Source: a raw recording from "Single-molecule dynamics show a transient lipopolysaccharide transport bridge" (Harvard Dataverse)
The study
The authors film single dye-labelled subunits (LptA, B, C, D or E) of the machine that carries lipopolysaccharide (LPS) from the inner to the outer membrane, in bacteria inferred to be live Escherichia coli. Other recordings change LptC or inhibit LpxC.

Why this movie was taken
It is one of many recordings made to follow how each subunit behaves; this one is LptA, the periplasmic subunit, in untreated cells, at the fast rate used for tracking. Yellow to white is labelled LptA (tag and exact dye unknown), seen by TIRF, which lights only the side of each cell next to the coverslip. Blue is cell bodies from one inverted phase-contrast still taken about 24 s earlier and repeated in every frame; it cannot show change and may be slightly offset. 150 consecutive frames, 0.10 s apart, 0 to 15.2 s: the start of a 51 s recording. Spot-rich 30.7 µm square crop, 0.080 µm per pixel, lightly smoothed, static background subtracted, fixed contrast (brightest objects saturate), no bleach or drift correction. No stimulus is recorded. Spots can vanish by bleaching, blinking or leaving the lit zone; some may be dye on the glass.

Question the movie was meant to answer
Where do labelled LptA spots appear relative to the cells, and how does each behave in position and brightness over time?

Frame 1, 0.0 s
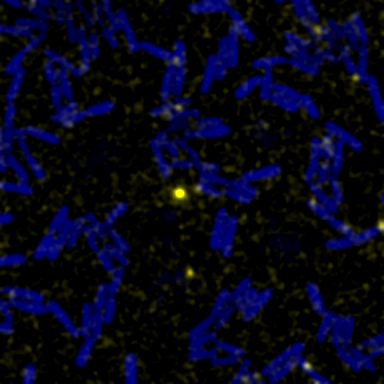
In Gram-negative bacteria such as these, inferred to be *E. coli*, LPS is finished at the inner membrane and has to cross the watery periplasm to reach the outer membrane. In other work, the ATP-driven LptB2FG complex extracts it and passes it to LptC; LptA's jellyroll domains then form a greasy groove leading to LptD and LptE, which insert it into the outer leaflet. LptA is the soluble link, so its motion is informative: an unbound molecule should roam the periplasm fast enough to blur within a frame, whereas one built into a bridge would be tethered to both membranes and hold nearly still. The recording asks which behaviour labelled LptA shows, and for how long.

At the start, rods lie singly and in clusters, and only a few carry a distinct LptA spot. These spots are mostly dim and often sit at cell ends or where cells touch, as at the pole nearest the brightest object, though the still's possible offset makes exact placement uncertain. Most cells show only haze near background, so labelled LptA is probably sparse, diffuse or out of the lit zone. The brightest spot and a weaker one lie on cell-free glass, probably stuck dye or debris rather than working bridges. One frame cannot yet separate bound from mobile LptA.

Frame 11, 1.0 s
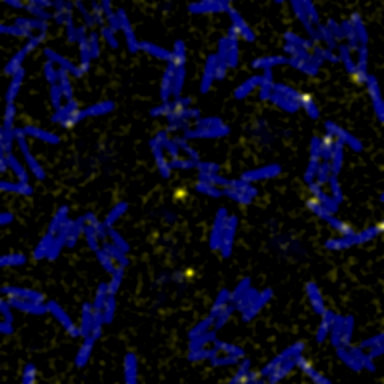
Some labelled LptA molecules now hold nearly still for several tenths of a second. A free periplasmic protein this small should smear within one 0.1 s exposure, so these are probably molecules held by something, with assembled Lpt bridges the obvious candidate. A spot appears by 0.5 s where two cells meet in the upper-right group and is still in place at 1.0 s. Near the lower edge, a spot appears on one cell by 0.2 s, shifts only a few tenths of a micrometre, and is gone at 1.0 s, while its neighbour persists but dims. The faint polar spot beside the brightest object had already gone by 0.2 s.

Such appearances fit LptA being captured from a diffuse pool, and losses fit release, but blinking, bleaching or moving through the lit zone would look the same. Even the cell-free spots, which stay fixed, vary: the brightest dims late and the weaker one fluctuates. Stillness and brightness changes alone therefore cannot prove binding or unbinding.

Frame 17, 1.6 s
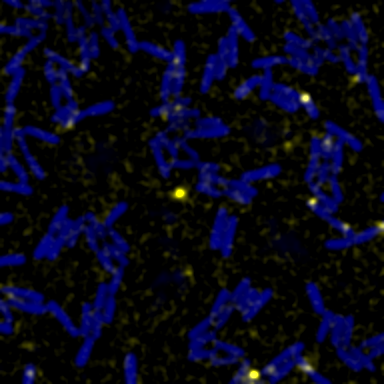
Labelled LptA stays in place at some sites while it appears and disappears at others, as expected if a few molecules are held in long-lived complexes. The spot where two cells meet in the upper-right group, present since 0.5 s, neither moves nor fades appreciably.

Near the lower edge, LptA seems caught in the act of moving. A spot on the cell cluster is bright by 1.2 s and nearly still through 1.4 s. At 1.5 s it loses over a third of its signal just as another, about 1.3 µm away, doubles; by 1.6 s the second is very bright and the first nearly gone, while their combined signal barely changes. One mobile molecule or cluster crossing mid-exposure would give this, and a free periplasmic protein could cover that distance in 0.1 s. Two molecules switching oppositely by chance remain possible, especially if the sites lie on different cells, which the offset-prone still cannot settle.

The polar spot beside the brightest object returns intermittently from 1.2 to 1.5 s, so its earlier loss was not final; blinking or repeated capture there could explain this. On glass, the brightest object recovers and the weaker one fades, showing that dye behaviour alone can mimic binding and release.

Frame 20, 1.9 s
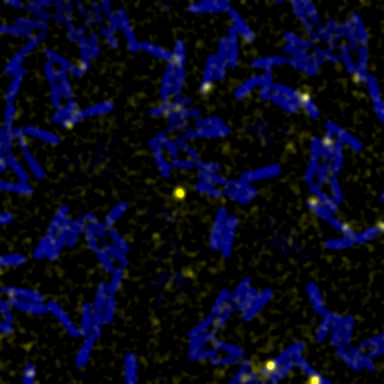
Held and moving LptA now appear side by side. At the tip of a cell in the upper-middle group, a spot appears by 1.7 s and stays within about 0.3 µm through 1.9 s, as capture from a diffuse pool would look, although dye recovery or entry into the lit zone would too. The spot where two cells meet in the upper-right group remains in place, now over a second old, though slightly dimmer.

LptA at the lower edge behaves differently. The spot that took over at 1.6 s holds through 1.7 s; at 1.8 s the earlier site, about 1.4 µm away, lights again beside it, and by 1.9 s only that earlier site is bright. A molecule shuttling between two resting places would do this, but at 1.8 s the pair is brighter together than in the frames on either side, so a second molecule or cluster is also plausible. On the neighbouring rod, signal stretches along the cell at 1.8 s and is compact and much brighter about 0.9 µm farther along at 1.9 s. LptA may have slid within the periplasm and then slowed, but the brightness rise leaves a second molecule or cluster equally possible.

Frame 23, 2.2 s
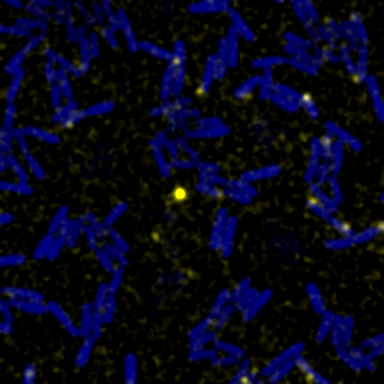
Labelled LptA splits more clearly into held and mobile behaviour here. The spot where two cells meet in the upper-right group stays in place, now for about 1.7 s, and after dimming at 2.0 s it recovers. It is still the best candidate for a bridge-bound molecule.

The spot at the upper-middle cell tip creeps another 0.6 µm around or past the pole by 2.2 s and weakens, while its neighbours barely move. LptA there may be loosely held, for example bound to a mobile inner-membrane partner, though a replacement molecule could look similar.

At the lower edge, the very bright spot dims at 2.0 s and is gone by 2.1 s, when weak signal returns at its partner site about 1.5 µm away. LptA moving back and dimming on the way would look like this; so would a dye switching off mid-exposure, several dyes failing in turn, or LptA leaving. The spot on the neighbouring rod holds until 2.0 s, then fades and gives way to weaker signal spread along the cell, as release into the periplasm would look, although bleaching plus a second molecule would too.

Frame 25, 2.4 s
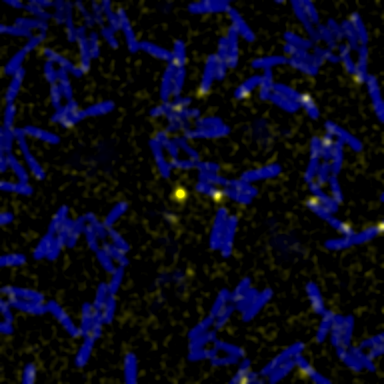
Labelled LptA gathers, slows or rises into the lit zone at two places on cells. In the central cluster, about 3 µm from the brightest object on glass, a faint signal at a cell end strengthens at 2.3 s and is bright and compact by 2.4 s, shifting less than about 0.2 µm. One dye switching on would normally give only one intermediate frame, so the graded rise leans toward a molecule slowing, moving nearer the glass, or being joined by others; single-dye flicker remains possible.

In the upper-right group, signal spread near the end of a short rod becomes a compact spot at 2.3 s and remains at 2.4 s. Mobile LptA being captured would look like this. The nearby spot where two cells meet is still fixed after about 1.9 s.

The spot at the upper-middle cell tip shows little further creep and stays weak, so its LptA is not in steady directed motion. On glass, the weaker spot has sunk to about a third of its 1.0 s level but still lingers, so dye away from any cell can fade by degrees, which again argues against reading dimming as unbinding.

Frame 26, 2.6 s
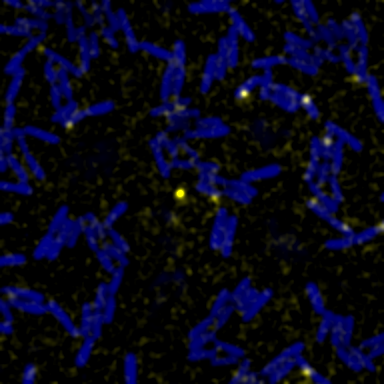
LptA's hold looks brief at some sites and durable at others. The bright spot at the cell end in the central cluster has lost about 40% of its signal by 2.6 s, and what remains sits about 0.3 µm away, just off the cell outline. Its LptA may have loosened and begun to move, or one of several dyes failed and shifted the apparent centre. The earlier graded rise therefore need not mean stable capture.

LptA at the upper-middle cell tip is no longer detectable, ending its weak, creeping phase. In the upper-right group, by contrast, the spot near the end of the short rod stays compact and that where two cells meet is fixed after about 2.1 s. Because these persist while several spots in the right-hand cluster dim in place, a field-wide loss of focus or illumination is unlikely. Local release, movement out of the lit zone or dye failure fits better, and tethering by Lpt bridges remains a likely reason for the long-lived pair.

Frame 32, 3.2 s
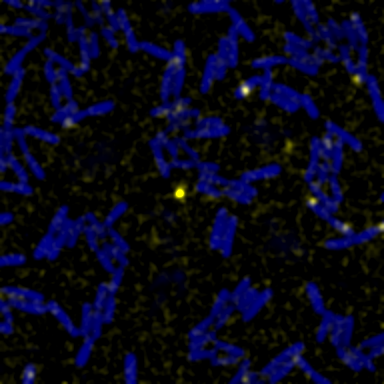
The two steadiest LptA signals in the upper-right group now part ways. Where the two cells meet, LptA signal weakens over several frames from 2.7 s, its last trace within about 0.3 µm of the original place, and is gone by 3.1 s, ending a stay of about 2.5 s. A bridge coming apart could release LptA this way, but with so little drift, dye failure is equally plausible. Several dyes failing in turn would also explain the gradual fade.

On the short rod, LptA persists but is not rigidly fixed: its spot wanders within about 0.3 µm, stretches along the cell at 2.9 s, dims at 3.1 s and is bright and compact again at 3.2 s. This suggests LptA held by a slowly mobile partner, or brief escapes and recapture, so my case for a tethered bridge there is weaker.

At the lower edge, LptA on the rod is mobile: its bright spot halves and shifts about 0.6 µm at 2.8 s, then weaker signal reappears up and down the cell until 3.0 s. LptA at the lower-left cell end of the right-hand cluster meanwhile recovers from its dip at 2.6 s. These opposing changes argue against field-wide bleaching or defocus.

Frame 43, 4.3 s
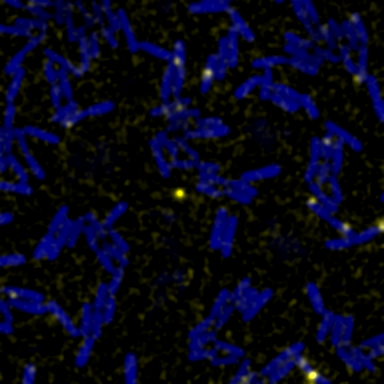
LptA is held at several sites on cells while other sites gain or lose signal, so the field looks like many short stays against a few longer ones. On the short rod, LptA has lost most of its signal by 3.4 s and only a faint trace lingers, which fits the loose hold I suggested but equally fits dye failure.

The clearest gain is on a rod at the lower edge. Stretched signal there gives way to two compact LptA spots about 1.2 µm apart, both present at 3.7 and 3.9 s, so at least two molecules or clusters share that cell. One dims and partly recovers while the other stays within about 0.3 µm and is very bright at 4.3 s, as capture at separate bridges could look.

In the upper group, spread signal on one rod at 4.1 s is compact at 4.3 s, probably LptA slowing. LptA at the lower-left end of the right-hand cluster stays put throughout, now the better candidate for tethering.

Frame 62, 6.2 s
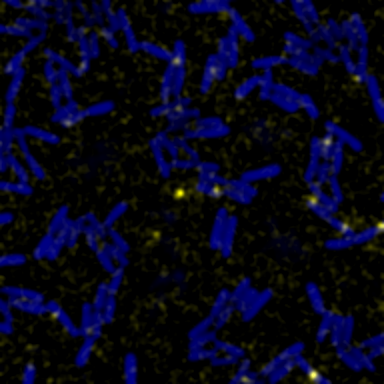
LptA now shows its clearest split between long and short stays. In the right-hand cluster, LptA has been at the lower-left cell end since the first frame, over 6 s ago, and two nearby cell-end spots have also held their places throughout. Freely diffusing periplasmic LptA could not do this, so tethering by Lpt bridges is the likeliest cause, although glass-stuck dye beside a cell is not excluded.

On the lower-edge rod, both LptA spots are bright from 4.4 to 5.5 s, still about 1.3 µm apart. One then drops to about a third within a single frame at 5.6 s, leaves weak signal spread along the rod, shows about 0.5 µm away at 5.8 s and is gone by 5.9 s, while the other stays. Each therefore ends independently, and the weak, shifting remainder leans toward a molecule let loose, though dye loss plus a second molecule would also do.

Elsewhere LptA returns. The compact signal on the upper-group rod is lost by 4.6 s but is back within about 0.5 µm at 5.9 s, and the central cluster lights again from 5.8 to 6.2 s about 0.4 µm from its 2.4 s spot. Repeated capture in a preferred region would look like this, as would a blinking dye on a molecule that never left.

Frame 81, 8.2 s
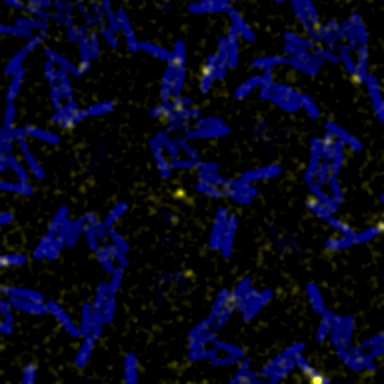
LptA on the lower-edge rod shows that a long-lasting signal need not be rigidly anchored. It stays compact and bright but shifts about 0.6 µm along the cell, mostly between 6.5 and 7.1 s, then holds still. That is far slower than free periplasmic diffusion and fits a complex dragged by membrane-embedded partners, though an unresolved replacement molecule could mimic it. A second LptA signal about 1.2 µm away is bright from 7.5 to 8.0 s and weak and spread by 8.2 s.

In the central cluster, LptA lights up at places roughly a micrometre apart, disappears between them, and is spread at 7.5 s. This weakens the idea of one preferred capture site; mobile or separate molecules fit better.

On the upper-group rods, signal is faint or absent near 7 s, spread at 7.4 to 7.5 s, and from 7.8 s compact and fixed to within a few hundredths of a micrometre, the most capture-like sequence so far. LptA also stays about half a second at a cell end in the upper-right group, from 6.9 to 7.4 s, and a faint signal settles in the lower-middle cluster by 8.0 s. LptA at the lower-left end of the right-hand cluster stays put at unchanged average brightness, as a tethered molecule should.

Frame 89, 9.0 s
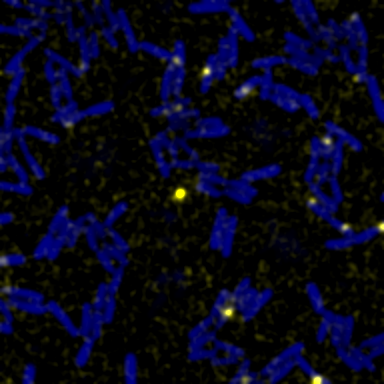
Labelled LptA shows both long holds and very short visits here. In the lower-middle cluster, a faint LptA signal stretches slightly at 8.7 s, then a bright compact spot stands about 1 µm away from 8.8 s through 9.0 s. The faint signal persists beside it, so a second molecule or cluster arriving, or a dye switching on, fits better than the first one moving.

In the upper-right group, LptA passes through within 0.3 s: spread where two cells meet at 8.4 s, bright and compact about 0.6 µm along at 8.5 s, dimmer another 0.3 µm on at 8.6 s, and gone by 8.7 s. The stepwise shift fits a mobile molecule pausing at most briefly. The signal stretched along the short rod at 9.0 s is about 5 µm off, on another cell. In the central cluster, LptA is bright at 8.4 s and again, elongated, at 8.7 s, vanishing each time, as mobile molecules pausing briefly would.

LptA at the lower-left end of the right-hand cluster flares at 8.8 s without moving, and the brightest glass object surges too by 9.0 s, so brightness gains alone do not establish recruitment. LptA on the upper-group rod remains fixed.

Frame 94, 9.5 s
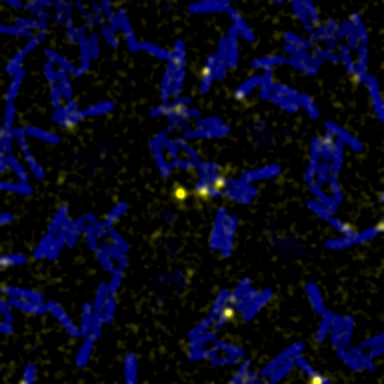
LptA's hold at the lower-left end of the right-hand cluster ends here after more than 9 s, and it looks more like release than dye failure. Its signal, in place since the first frame, stretches along the cell at 9.1 s with a second centre about 0.8 µm away, is faint and spread at 9.2 s and is undetectable by 9.3 s. A bleaching dye should vanish in place, so a bridge or other tether probably let go, although dye loss plus a passing second molecule could mimic it. A dim signal long held on a cell in the upper-left group gives the contrast: it drops out in place at 9.2 s, as bleaching would look.

The opposite sequence appears in the central cluster: faint spread LptA at 9.1 s becomes compact by 9.3 s, wavers, then brightens by 9.5 s, as capture would look. A second bright spot stands about 1.4 µm away at 9.5 s, so at least two molecules or clusters are present.

On the short rod, stretched LptA gathers at the pole about 0.6 µm away by 9.4 s, while the lower-middle spot stays fixed.

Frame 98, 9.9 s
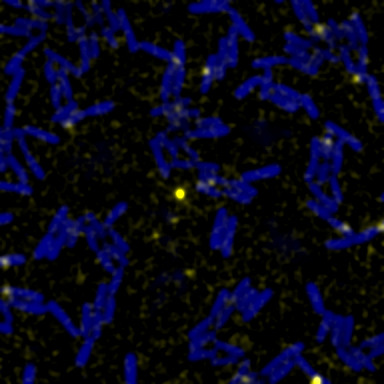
LptA appears to let go at several sites almost together. In the lower-middle cluster, LptA held still since 8.8 s stays put through 9.7 s, sits about 0.6 µm away and dimmer at 9.8 s, and is gone by 9.9 s. As in the right-hand cluster, movement before loss favours release over simple bleaching, though a second molecule could mimic it. Its faint neighbour lingers.

In the central cluster, one bright LptA signal shifts about 0.6 µm toward the other between 9.6 and 9.7 s, stretches at 9.8 s, and both are faint by 9.9 s. The apparent capture there was therefore brief, and a loose or transient hold is likelier than a stable bridge. LptA at the short rod's pole instead fades in place by 9.7 s, leaving release and dye failure unresolved.

LptA on the lower-edge and upper-group rods stays bright and fixed, and another signal builds in the far upper-right clump from 9.7 s, so a field-wide loss of light or focus is unlikely.

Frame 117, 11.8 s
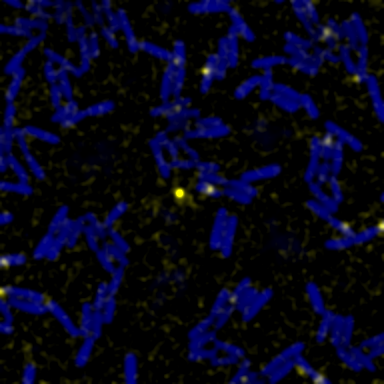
LptA stays locally mobile in two clusters while other molecules or clusters remain held. In the central cluster, LptA is undetectable at 10.2 s, spread at one cell end at 10.5 s, compact there at 10.8 s, spread again at 11.2 s, then compact almost 2 µm away at 11.5 s and about 0.8 µm from that at 11.8 s. Brief, weak capture between bouts of periplasmic diffusion would give this, as would different molecules lighting in turn. In the lower-middle cluster, held and visiting LptA sit side by side: the faint neighbour stays fixed, as it has since about 8 s, while another signal lights about 0.7 µm away at 10.3, 10.7 and 11.4 s and fades each time.

On the lower-edge rod, the LptA signal bright since about 4 s loses some 70% of its brightness in one frame, between 11.7 and 11.8 s, and the remnant lies about 0.2 µm away. A remnant favours partial dye loss or one member leaving a group, though this site lies so near the edge of the view that part of its signal may be cut off. LptA on the upper-group rod and at two right-hand sites holds its place, consistent with bridge tethering.

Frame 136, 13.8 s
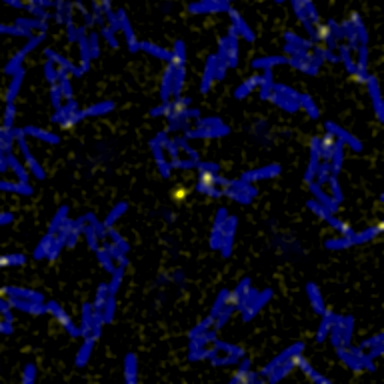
LptA on the upper-group rod, which I took as bridge-held, now behaves like a released molecule. Fixed for about 4.6 s, it is bright until 12.1 s, dims in place at 12.2 s, and shows only as spread signal about 0.9 µm along the cell at 12.4 s. After some frames without detectable signal, LptA is compact again at 13.0 s about 0.4 µm from the old site, then fades. Renewed mobility on the same cell argues for release, though the dimming in place also allows bleaching plus a second molecule.

At the lower edge, LptA surges where the rod meets its neighbours, with signal trailing along the rod at 12.1 s, a very bright spot from 12.2 to 12.5 s, and only a faint trace about 0.7 µm away by 12.9 s. Brief capture or several molecules meeting could do this. A second signal about 4 µm away stays compact and fixed from 12.0 to 13.6 s, then vanishes in place.

LptA in the central cluster is lost by 12.5 s, compact again at 13.1 s, weaker by 13.5 s, then bright about 1.2 µm from its 13.5 s position at 13.8 s, again suggesting transient holding. The faint lower-middle signal stays fixed. Two right-hand sites persist, even as the glass object dips at 13.2 s, so that dip is local.

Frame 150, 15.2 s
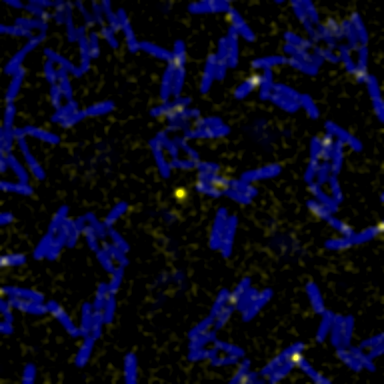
Labelled LptA keeps alternating between roaming and brief holding. In the central cluster, signal vanishes by 14.0 s and reappears compact at 14.5 s. From 14.6 to 15.0 s it sits within about 0.3 µm of the 13.8 s site, then at 15.2 s only spread signal remains, over 1 µm away. Transient capture and release would look like this, and the return leaves a preferred site possible, though different molecules could light in turn.

In the upper-right group, LptA spread on the short rod at 14.7 s is compact by 14.8 s and shifts again by 15.2 s, while a spot on another cell about 3.5 µm away appears at 14.5 s, creeps about 0.4 µm and fades by 15.0 s. At the lower edge, LptA near the rod's junction brightens and dims while shifting several tenths of a micrometre, and a second signal about 2 µm away shows only from 14.8 to 15.1 s.

Several right-hand sites and the faint lower-middle signal persist. The movie therefore supports mixed behaviour: a few long holds, possibly Lpt bridges, among many short visits. With so few molecules over 15 s, binding lifetimes cannot be given, and dye failure still mimics release.

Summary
LptA is the periplasmic link in the Lpt bridge: in other work, LPS extracted by LptB2FG passes through LptC and along LptA to LptD and LptE (PMC8727689). Here labelled LptA was sparse and mixed in behaviour. About a dozen dim signals on or beside cells, mostly at ends and contacts, were present at or near the start; most kept position to within about 0.1 µm and lasted all 15.2 s. One, at the right-hand cluster's lower-left cell end, held for 9.1 s and then spread along the cell before vanishing. Brighter LptA came and went. Where two cells met in the upper-right group, it stayed from 0.5 to 3.0 s. On the lower-edge rod it was bright from about 4 to 11.7 s, shifting slowly along the cell, then lost some 70% of its signal in one frame. On the upper-group rod, mobile signal became fixed at 7.5 s, held to 12.2 s, and mobile signal followed. In the central cluster LptA alternated between spread and compact from 5.5 to 15.2 s, as transient capture would look. A few tethered molecules among many brief visitors is the likeliest picture, though dye blinking contributes an unknown share.

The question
Partly answered. Most distinct LptA spots lie on or beside cells, often at ends or contacts, but the offset-prone still prevents exact placement, and the brightest object is on glass. Some spots stay within about 0.1 µm for seconds; others stretch, shift or reappear around a micrometre away (1.5, 9.1–9.8 and 12.4–15.2 s). Well over half of the signals detected on cells last 0.3 s or less; two other recordings of untreated LptA show the same mix. Brightness changes are mostly local. Because most dim fixed signals neither faded nor vanished, bleaching looks slow, so many quick losses elsewhere are probably departure or blinking; this assumes the dim signals are the same dye, and glass-stuck dye also lasts. The movie cannot identify the holding partner, separate release from dye failure reliably, or give lifetimes.

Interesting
1. LptA signals sometimes spread or shift around their loss (5.6–5.8, 9.1, 9.8, 12.2–12.4 s). This could be release from a tether into the periplasm. Moderate-to-low confidence, since a second molecule could mimic it. Tracking every frame and comparing with fixed cells would show whether movement precedes loss more often than chance.

2. Compact LptA on the lower-edge rod moved about 0.6 µm, mostly between 6.5 and 7.1 s, then held still for over 4 s. It may belong to a complex that drifts with inner-membrane partners before anchoring at the outer membrane. Low confidence, not least because it ends beside the edge of the view. Two-colour tracking with LptC and LptD could test which partner it follows.

3. Brightness does not sort held from mobile LptA: brief signals (9.5 s) are roughly twice as bright as the long-lived right-hand sites, while the long hold on the lower-edge rod is brighter still. Bright spots may contain several LptA molecules, which self-associate in solution although a monomeric mutant still supports growth (PMC5575297); depth in the lit zone could also explain it, and the dim fixed signals may not all be LptA. Low confidence. Counting bleaching steps, or using the oligomerisation-defective LptA, would test this.

